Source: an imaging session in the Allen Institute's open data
# When a mouse settles into rest, its visual cortex changes which cells answer, and when

Half an hour into a visual task, this mouse gave up. She ran on for two minutes, stopped, started again a few times, and then sat still while the same pictures kept flashing. Her visual cortex did not simply turn down. Excitatory cells about 265 µm below the surface lost a third of their activity, while in three of four areas the typical cell 85 µm above them became more active. The upper cells' activity shifted from during each picture to just after it. One neuron that had been almost silent for thirty minutes became the most active in its field, firing on a late echo that followed one flash in five and also appeared in primary visual cortex.

All measurements below come from one session in one animal, with one field per area and depth. Results from other work carry a citation, and the mechanisms are proposals that this recording could not test.

## The circuit and the experiment

Primary visual cortex (V1) receives the eye's signals through the thalamus and passes them to a ring of higher areas. Anatomy places the lateromedial area (LM) just above V1, the anterolateral area (AL) next, and the anteromedial area (AM) near the top (D'Souza et al., 2022). Pyramidal cells of layers 2 and 3 carry much of the traffic between these areas. They vary with depth: in V1 the lower ones get more feedforward input from layer 4, and the upper ones more input from their own layer (Weiler et al., 2022).

The Allen Institute imaged 807 excitatory cells in all four areas at once, about 11 times a second, in a four-month-old female expressing the calcium indicator GCaMP6f. Of these, 312 "upper" cells lay near 180 µm, in layer 2/3. The 495 "deeper" cells lay at 261–270 µm, probably at the bottom of that layer or the top of layer 4. "Activity" here means the summed size of a cell's calcium events, which mostly reflect bursts of spikes.

One of eight photographs, familiar from 12 earlier sessions, flashed for 0.25 s every 0.75 s. The mouse earned water by licking when the picture changed. Occasionally a flash was left out. Five minutes of grey screen came before and after the hour-long task, and a repeated film closed the session.

For the first 30.5 minutes, called **work** here, she ran at an average of 21 cm/s and reported 94 of 116 changes, typically in 0.33 s. She licked on 2 of 18 sham changes. For the last 23 minutes, called **rest**, she barely moved and reported none of 134 changes. Her pupil was 21% narrower and fluctuated widely.

## 1. The cortex switched when the mouse settled

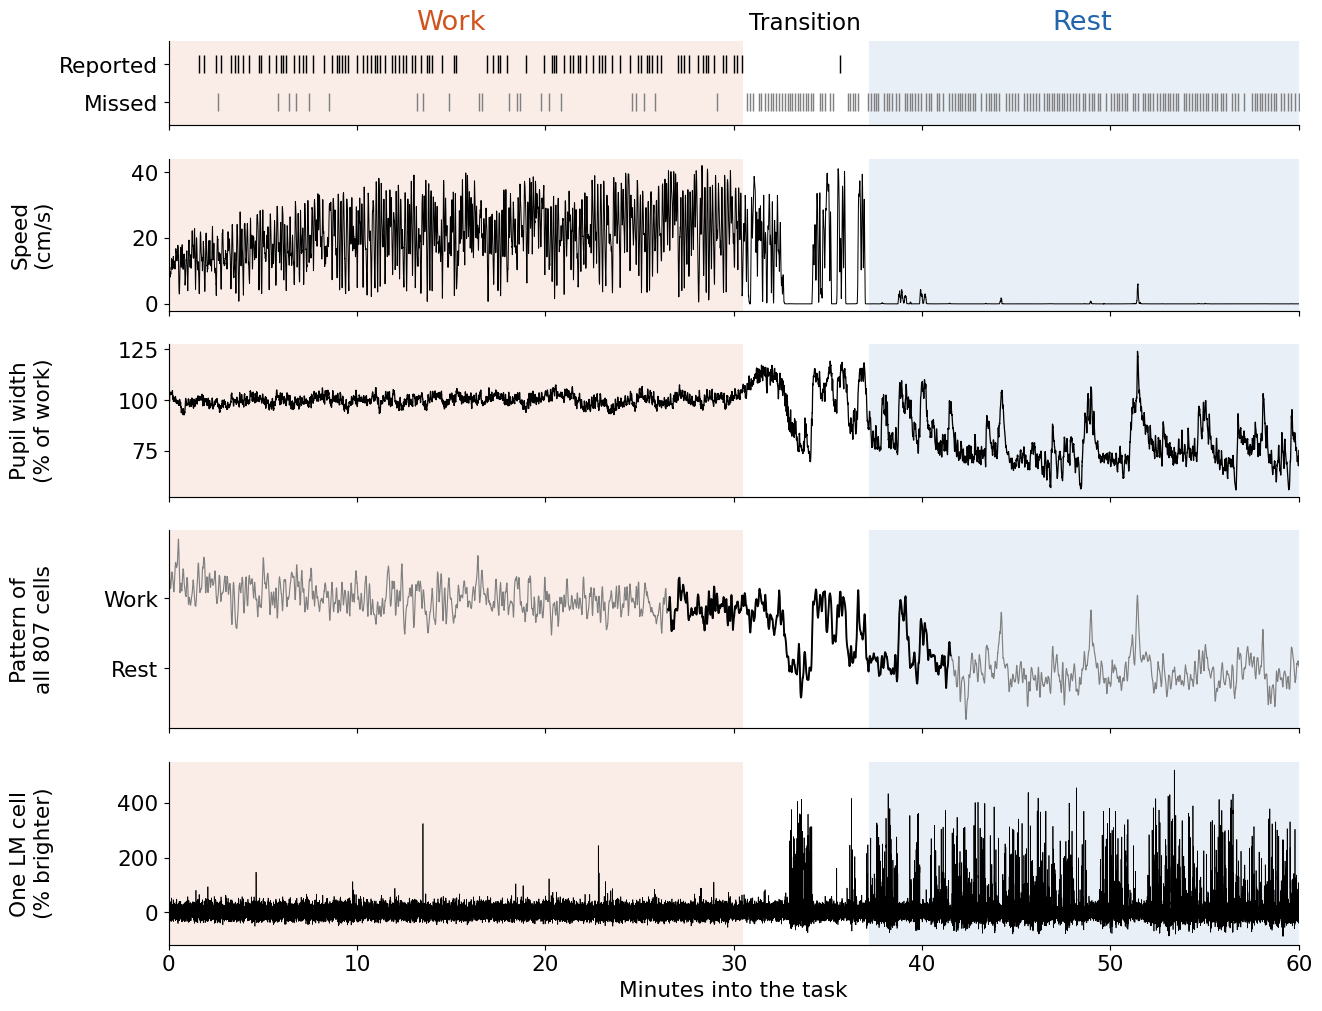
Between work and rest, 48% of cells at least doubled or halved their activity, compared with 26% between the two halves of work. The fourth row of the figure scores the whole population from 0 (rest pattern) to 1 (work pattern). Its black stretch played no part in defining those patterns.

The transition briefly separated performing from running. For two minutes the mouse missed 12 changes in a row, licking only at the wrong moments, while still running at 18 cm/s with her pupil 10% wider than before. The population hardly moved: it scored 0.81, against 0.87 in the last minutes of work. When she settled, it changed over about 15 s as her pupil narrowed, and averaged 0.04 over the following still spell. When she ran again, it returned to 0.85. Bleaching or a slow drift of focus could not reverse in this way.

The pattern followed pupil width (correlation 0.80) somewhat more closely than speed (0.69). Brief stops during work left it at 0.88, and even in lasting stillness a wide pupil went with a partial return, to 0.31. A likely cause is the chemistry of arousal. Cortical acetylcholine fibres stay active during locomotion and sustained pupil dilation, and noradrenaline fibres track rapid dilations (Reimer et al., 2016). Neither was measured here.

## 2. Deeper cells faded while many upper cells woke up

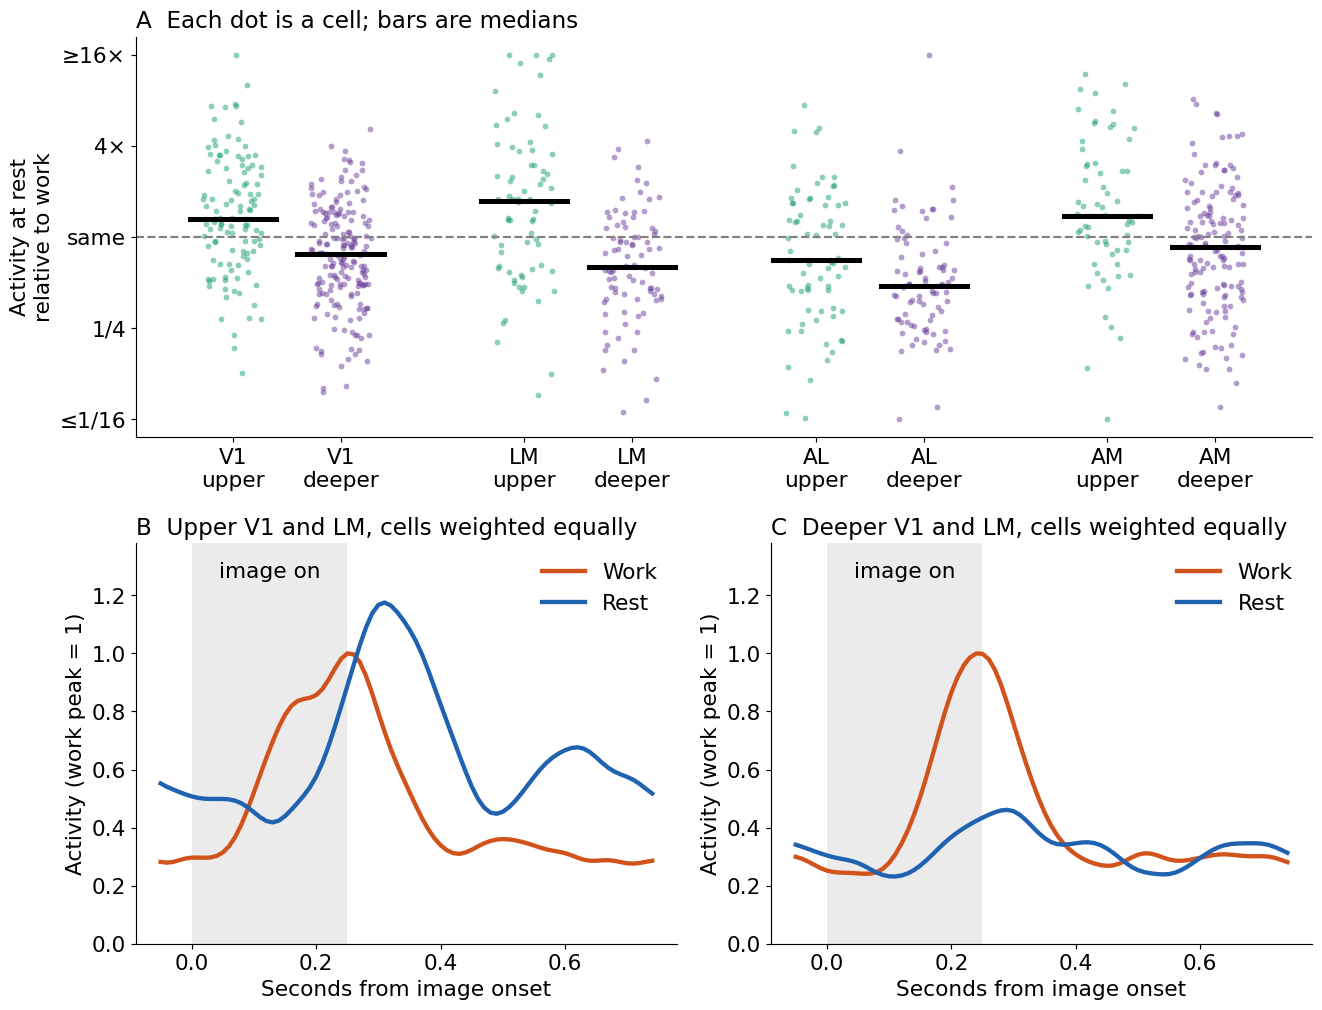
At rest the median deeper cell had 0.68 times its working activity, and the median upper cell 1.29 times (panel A). The upper and deeper values were 1.32 and 0.78 in V1, 1.73 and 0.64 in LM, and 1.38 and 0.86 in AM. AL fell at both depths, to 0.71 and 0.48, but in the same order.

The upper cells redistributed their activity without adding to it. Their total stayed at 96% of its working level, or 87% without one exceptional LM cell, while the deeper total fell to 68%. At both depths the busiest cells declined and the quietest rose. The upper planes held more quiet cells, which accounts for about a third of the depth difference. The share of cells whose firing was timed to the flashes dropped from 51% to 27% in the deeper planes, and only from 39% to 33% in the upper ones.

Information about the picture followed suit. Deeper V1 cells identified which of the eight images had just flashed on 56% of held-out flashes during work and 30% at rest, where chance is 12.5%. Upper V1 cells slipped from 58% to 49%. All cells together went from 89% to 77%.

The depth difference survived matching the direction of gaze and dropping cells that overlapped between planes. It also survived fully subtracting the glow of the surrounding axons and dendrites, the neuropil. The deeper cells had not faded from view, since in V1 the closing film doubled their activity. The upper cells' rise is the less secure half of the result. It was not evident in the first still minutes and was clearest later, when the pupil was narrowest, so time on task may contribute.

One explanation is that arousal strengthens feedforward drive, on which deeper cells depend most. Weaker drive would also recruit less inhibition, freeing quiet upper cells. Deeper V1 and LM cells did not, however, behave like an earlier relay. During work the typical responsive cell peaked about 0.25 s after image onset at both depths.

## 3. At rest, upper cells favoured the end of the picture

The response also moved in time (panels B and C, which leave out the exceptional LM cell). With every cell weighted equally, activity in upper V1 and LM fell to 80% of its working level during the image and rose to 188% just after it. The peak shifted from 0.25 s to 0.31 s after onset, when the screen had returned to grey. Deeper cells lost much of their early response and gained no late one.

A few powerful cells magnified this shift in the summed activity, which fell to 58% during the image and rose to 171% after it. One V1 cell quadrupled its late response and supplied about half of that gain. Still, two thirds of upper V1 and LM cells gained some late activity.

The shift came largely from a change in which cells fired. Of 50 upper V1 and LM cells that responded in both states, 29 kept their peak within 0.05 s, while 15 moved later and 6 earlier. Across all areas, responses established during work mostly shrank, to a median 43% if they peaked during the image and 53% if they peaked after it. Meanwhile 21 newcomers in upper V1 and LM responded only at rest, typically peaking at 0.36 s. One upper V1 cell ignored all 439 showings of a particular picture during work, then fired just after 53 of 195 showings at rest.

Among all 180 cells that responded in both states, 102 kept the same favourite picture. Yet a readout of the population built during work identified only 57% of resting flashes, against 77% for one built at rest. An area listening to these cells would do better if it allowed for the animal's state.

The late responses may be rebounds from inhibition that builds up while the picture is on. Because every flash lasted equally long, a response to the picture's end cannot be told from a much delayed response to its start.

## 4. One LM cell revealed an echo in the network

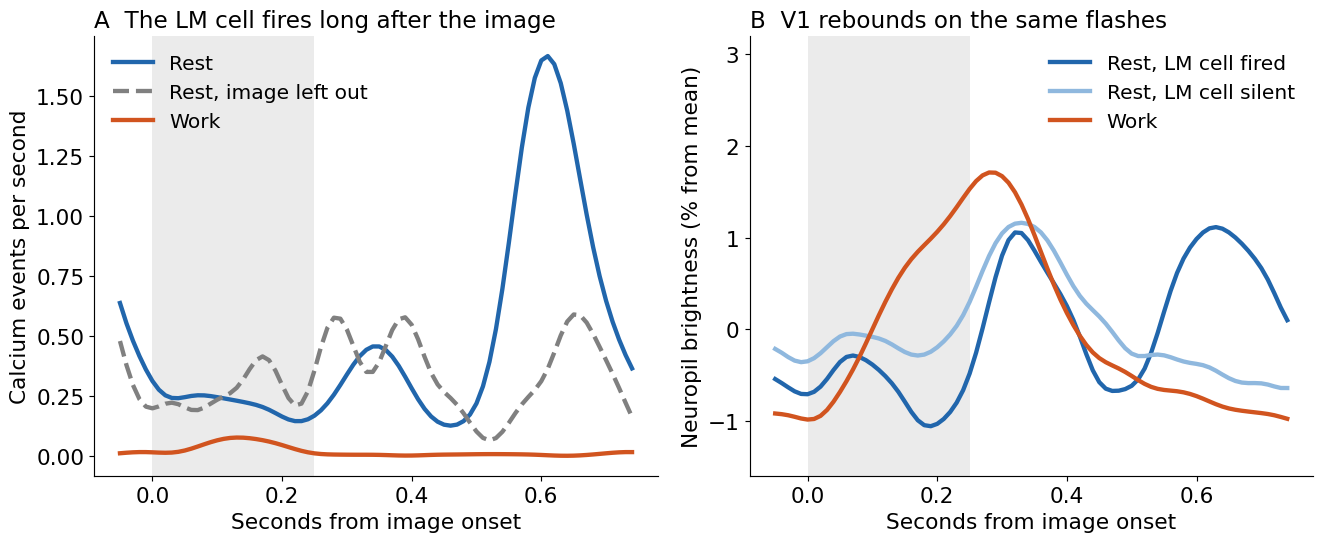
The session's most unusual neuron lay in upper LM and appears in the bottom row of the first figure. At rest it fired about 0.62 s after image onset, well into the grey interval (panel A). It did so after 352 of 1,766 flashes at rest and after 3 of 2,345 during work. It began 17 s after the mouse first settled and fell silent when she ran again. Neither brief pauses during work nor two still minutes before the task released it. At rest it produced 32% of all the activity among the 71 cells in its plane.

Unlike the sharply selective cells around it, it followed all eight pictures, on 10–32% of showings. Its timing might suggest that it anticipated the next flash, but it mainly depended on the previous one. When that flash was left out, it fired at the usual moment on only 4 of 64 occasions, 6% instead of 20%. Flashes timed its firing but were not essential to it. On the grey screen after the task it still fired 11 times a minute, against 25 among the resting flashes.

The cell was marking a wider event. During work, each flash raised one smooth wave in the V1 neuropil. At rest, on flashes when the LM cell fired, the V1 neuropil showed three waves, near 0.07, 0.33 and 0.62 s (panel B). The third was a 1.7% rise in brightness, whereas on other flashes the signal simply decayed after the second. This echo was about as large in LM (1.6%) and weak in AM (0.5%) and AL (0.2%). Another 47 cells tended to fire with it, where about eight would by chance, and 43 of them lay in V1 or LM. The tissue moved no more on these flashes than on others. On the grey screen, too, the cell fired as V1 dipped and then surged, by about 3%, so the resting network could make such events unprompted.

The spacing of the waves corresponds to nearly 4 Hz. Mouse V1 is known to produce visually evoked 3–5 Hz oscillations that reduce its responsiveness (Einstein et al., 2017). Familiar stimuli promote a similar rhythm (Gao et al., 2021), and such rhythms have been tied to the loop between thalamus and cortex (Nestvogel and McCormick, 2022). My guess is that the picture's onset and offset, 0.25 s apart, push this loop twice, and the resting circuit swings once more by itself. But only that one free beat was evident, and no 4 Hz rhythm stood out on the grey screen, although the imaging was barely fast enough to resolve one. The echo could equally be a single rebound from a brief silence.

## 5. AM amplified changes most when the mouse acted on them

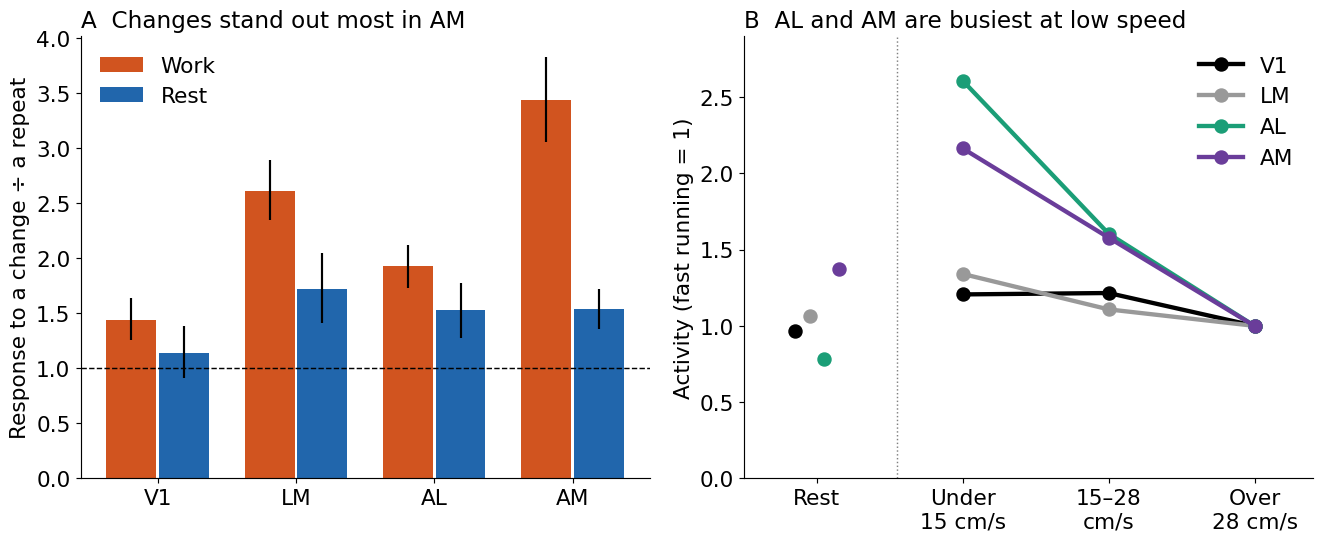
As usual in this task, a picture evoked more activity when it had just changed than when it repeated. During work the ratio was 1.4 in V1, 2.6 in LM, 1.9 in AL and 3.4 in AM (panel A, with 95% intervals). At rest the ratios were 1.1, 1.7, 1.5 and 1.5, so AM's lead vanished. V1's small excess disappeared under full neuropil subtraction, while AM's ratio remained 2.8. It was also 2.8 at matched running speed.

AM carried both the change and the response to it. Its ratio was 3.7 for reported changes, 2.0 for the 22 changes missed during work, and 2.2 when the mouse wrongly licked at a repeat. In the first quarter second, before the lick, reported changes already gave 4.6 and wrong licks only 1.7. LM amplified changes about as strongly in that early window, and AM pulled ahead only as the mouse braked and licked. AL responded about equally to correct and wrong licks (1.9 and 1.8), so its apparent change signal during work may largely reflect movement.

Missed pictures still reached the cortex, since the population identified the new image on all 22. Nor did running alone restore the amplification. On a dozen changes that the mouse ignored while running in the transition, AM gave 2.2 and LM 1.7, much as on earlier misses. That sample is small, but it suggests that arousal sets which cells are active and that responding to a change goes with something further.

Adaptation to the repeated picture probably supplies the modest excess that remains at rest. Feedback related to attention or the coming movement could supply the remainder.

## 6. AL and AM were busier in slow running than in fast running or rest

Running is often described as boosting visual cortex. Within the working period, however, 116 cells were more active when the mouse ran slower, and only 16 when she ran faster, counting only moments without licking. Cells preferring low speed made up 30% of AL and 21% of AM, but 8% of LM and 5% of V1. Below 15 cm/s, AL was 2.6 times and AM 2.2 times as active as above 28 cm/s (panel B). The pupil differed by only about 1% between these speeds.

These were not cells that liked stillness. About 80 of them, picked from the first half of work, were six times as active at low as at high speed in the second half. At rest they reached only 1.4 times their fast-running level. Across all cells, speed preference said almost nothing about what a cell would do at rest (correlation 0.06). Stricter allowance for neuropil, or for tissue motion, gaze and pupil, left 71 and 82 low-speed cells, still mostly in AL and AM.

Stopping to drink was different again. For the two flashes after a rewarded change, V1 fell to 35% of its running level with the pupil still wide, while AM stayed above its own, at 130%. After missed changes V1 fell only to 74%, so adaptation explains just part of this dip.

The low-speed cells were as active at a steady slow pace as during braking. AL and AM border parietal cortex and may receive signals about gait or posture. The mouse also tended to slow as more repeats went by, so these cells could reflect her readiness to respond. The session cannot separate the two.

## 7. Nearly a quarter of the cells gave no detectable answer

The pictures were carried by few cells. About 2% of cells produced an event after a given flash, and the most active 5% supplied 40% of all activity during work. One upper V1 cell answered 78% of the showings of a single picture and 7% of the other flashes. It alone supplied a quarter of its plane's activity.

In all, 57% of cells were timed, often weakly, to the flashes in at least one state: two thirds in V1 and LM, 60% in AM, and only 28% in AL. Of the 343 others, 30% followed the film reliably, nearly the same share as among the flash-driven cells (31%). Indifference to eight familiar pictures therefore did not mark a cell as non-visual.

Omitted flashes raised activity in 42 cells (5%) during work. As a group these cells were quietest during and just after a picture and began to climb before the missing one was due. That fits release from suppression, and resembles the uninterrupted ramps seen in electrical recordings from this task (Nitzan and Buzsáki, 2025).

This left 182 cells (23%), including 46% of those in AL, with no detectable response to flashes, changes, omissions or film. They were active, with a median 0.9 events a minute against 1.9 for flash-driven cells, and their signals were no noisier. Of the 70 in AL, 16 preferred slow running. Some of these cells probably need motion or features that were never shown, and the AL field may have viewed an unhelpful part of the screen. Others probably respond too weakly to detect one at a time: together the 182 still identified the picture on 20% of working flashes, against 12.5% by chance. The count depends on the sensitivity of the test and is best read as an upper limit.

